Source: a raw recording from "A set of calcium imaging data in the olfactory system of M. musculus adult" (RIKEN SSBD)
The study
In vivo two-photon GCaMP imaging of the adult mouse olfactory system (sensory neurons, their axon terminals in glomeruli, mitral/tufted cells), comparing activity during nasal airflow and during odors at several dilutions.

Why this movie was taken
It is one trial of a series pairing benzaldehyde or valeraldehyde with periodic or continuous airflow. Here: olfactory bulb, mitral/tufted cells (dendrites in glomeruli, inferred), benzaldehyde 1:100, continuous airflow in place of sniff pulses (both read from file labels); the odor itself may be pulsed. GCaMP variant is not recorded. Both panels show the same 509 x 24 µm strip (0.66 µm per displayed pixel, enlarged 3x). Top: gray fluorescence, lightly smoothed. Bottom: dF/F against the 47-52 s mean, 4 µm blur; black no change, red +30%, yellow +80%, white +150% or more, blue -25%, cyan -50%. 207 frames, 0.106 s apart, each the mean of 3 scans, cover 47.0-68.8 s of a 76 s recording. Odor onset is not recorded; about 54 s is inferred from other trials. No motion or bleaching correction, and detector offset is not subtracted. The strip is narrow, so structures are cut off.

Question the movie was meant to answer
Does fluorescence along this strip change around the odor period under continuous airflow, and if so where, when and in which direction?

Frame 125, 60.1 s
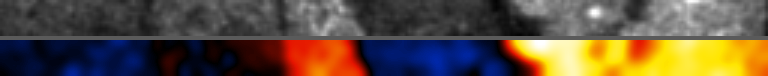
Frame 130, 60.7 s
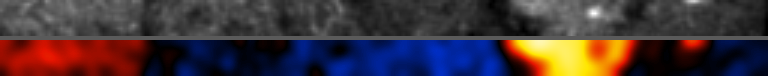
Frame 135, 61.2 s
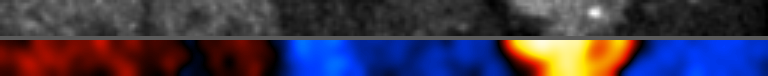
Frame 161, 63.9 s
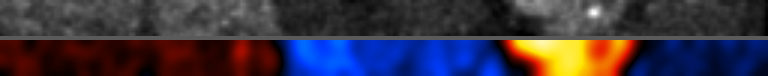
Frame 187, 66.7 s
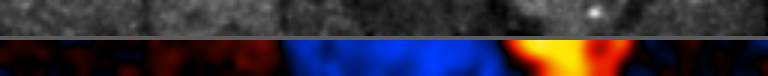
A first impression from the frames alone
One glomerulus-sized zone keeps a steady, slowly fading calcium elevation for over 8 s after all bursting stops. Seen: after the tenth burst (about 60.2 s) the dim-zone dendrites settle at about 95% above reference and fade smoothly to 55-60% by 68.8 s, while both flanking patches are at or below reference from 60.7 s. Its troughs had already climbed during the train, from about 50% to 75%. Neighboring patches clear calcium in about 0.3 s, so sensor decay alone cannot explain this if the sensor is the same. Notes on sister valeraldehyde trials put this zone near reference by this time. Inference: benzaldehyde may linger at this receptor type, or the glomerular network (external tufted cells, recurrent glutamate) may keep itself active. A burst-coded input becoming a persistent output in one glomerulus only is the strongest unexplained behavior here.

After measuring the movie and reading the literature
One odor glomerulus stays lit after odor pulses
In 2 of 2 benzaldehyde trials and 0 of 4 valeraldehyde trials on one strip of mouse olfactory bulb, 1 of 6 measured patches stepped up to a high calcium signal when a train of bursts ended and faded over more than 8 seconds, while the other patches excited by the odor fell to or below rest; why it stays lit was not tested.

The cause is untested: odor in the nose and receptor-axon activity were not recorded. What follows separates what was seen from what is inferred.

In this strip of mouse olfactory bulb, benzaldehyde drives ten calcium bursts about 0.6 s apart. When they stop near 60.3 s, 3 of the 4 excited patches are at or below rest within about a second. The fourth, about 80 µm wide and dark before the odor, settles near 96% above reference and is still at 58% at 68-68.8 s; in the repeat it goes from 101% to 62%. The two traces superimpose after a one-frame shift (r = 0.985). So the plateau appears in 2 of 2 benzaldehyde trials, and in 0 of 4 valeraldehyde trials, where the patch responds only weakly. It rests on one field.

Two measurements sharpen it. The patch can lose signal quickly, from 132% to 45% in 0.42 s after the first burst, although not to baseline. And in 2 of 2 trials the signal climbs after the last burst, from 75% to about 95% and from 79% to 104%, within half a second. Slow sensor decay alone predicts no such rise. Bursts and plateau share a pixel pattern (r = 0.91), which makes a separate slow compartment less likely but does not exclude it. Drift, saturation and light spread are too small, and the 3-scan averaging and 4 µm blur cannot make an 8 s plateau, though they blur the step.

The step coincides with a rebound in one patch that had been depressed. I infer that lifted inhibition uncovers a steady drive, most simply benzaldehyde left in the nose acting on a sensitive receptor type (about 0.5). Against this: the fade begins slowly and is as linear as exponential, two other patches go down at that moment, and the same rebound occurs in valeraldehyde trials without a step. Slow receptor offset (0.15), a self-sustaining network (0.2) and a slow compartment (0.12) remain open. The tufted-to-mitral excitation I found in slice lasts only about 1.5 s. Continued delivery is unlikely.

The first reader was right about the plateau and rising troughs; the choice between lingering odor and network persistence stays open.

The source paper could not be read and may plot this series. The nearest paper opened reports cells outlasting optogenetic drive of one glomerulus; an 'odor afterimage' in the bulb is in print but could not be opened. What I did not find in the opened passages is the step up beside suppressed neighbors. Imaging receptor axons during the plateau would decide.

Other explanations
1. Self-sustained glomerular or M/T activity, about 0.2. For: calcium rises after the drive stops, in 1 of 6 zones. Against: tufted-evoked mitral bursts in slice last about 1.5 s, not over 8 s. Not excluded.
2. Slow receptor-neuron offset without lingering odor, about 0.15. Same prediction as lingering odor here; not separable.
3. Slow sensor, slow clearance or a slow second compartment (for example interneurons), about 0.12. For: many interneuron signals outlast optogenetic drive by seconds; the fast falls stop at 45-51%, so a slow part may coexist. Against: rise after the last trough, r = 0.91 pattern match. The rise (0.055-0.057 gray) is similar to or larger than the zone's whole displayed resting level (about 0.04, a check plot), so recovery of a depressed resting signal hardly explains it; the unknown black level makes this argument loose.
4. Odor still delivered to the end, about 0.02. Against: bursts in the other zones stop near 60.3 s, and in 118-119 the odor-period suppression of G6 ends near 60.5 s (assuming the same protocol).
5. Drift, focus, light spread or saturation, below 0.01. Airflow alone: against it, 116 and 117 (same airflow label, no plateau).

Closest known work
Nearest opened: PMC6175855 (passages): with optogenetic drive of one glomerulus, many interneurons outlast it by seconds and a few mitral cells outlast it. Same: activity outlasting drive. Differs: no odor, and its neuropil follows the stimulus, whereas here neuropil-scale signal persists.
PMC4219419 (passages): mitral cells show slow, rising and occasional off responses to 15 s odors; tufted cells adapt. Differs: single cells, no burst train.
PMC3578271 (passages): juxtaglomerular cells with transient OFF responses. Differs: transient.
PMC12044044 (passages): tufted cells excite mitral cells for about 1.5 s in slice.
PMC5960692 (passages): fly post-odor activity is odor-specific already in receptor axons; it cites Patterson 2013 for ongoing odor-specific activity in the vertebrate bulb.
PMC9352350 (passages): a dorsal glomerulus with benzaldehyde as primary odorant at about 8E-11 M; identity with this zone untested.
Not opened: PMC3761593 (Patterson, Lagier, Carleton 2013, 'odor afterimage'; not in the open collection). By title the same kind of phenomenon, and it may already contain this.
Left as possibly new: the step up at the end of a burst train in one zone beside suppressed zones.

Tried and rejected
A check returned nothing and was rerun in lighter form as a check. Rejected: drift, saturation, light leak from G6 (about 4%), airflow alone (116, 117), carry-over between benzaldehyde trials (zone gray is about 0.04 before odor in both, a check plot). Not decided: exponential against linear fade (residuals 3.4 vs 3.3 and 3.7 vs 3.5). Processing: averaging 3 scans and a 4 µm blur are far shorter and smaller than an 8 s, 80 µm plateau and cannot make it, but averaging can round burst peaks and troughs, so the last trough and the step size are approximate. The 47-52 s reference and the unremoved offset scale the percentage, not the direction; the gray panel shows the same plateau and step. The 24 µm strip cuts the zone off, so 'one glomerulus' is inferred, and the excerpt ends at 68.8 of 76 s, so full recovery within a trial is not seen. Movie 116 has a small bright spot near x 460 with its own tail after valeraldehyde (a check kymograph, by eye, not measured), so tails are not unique to this zone.

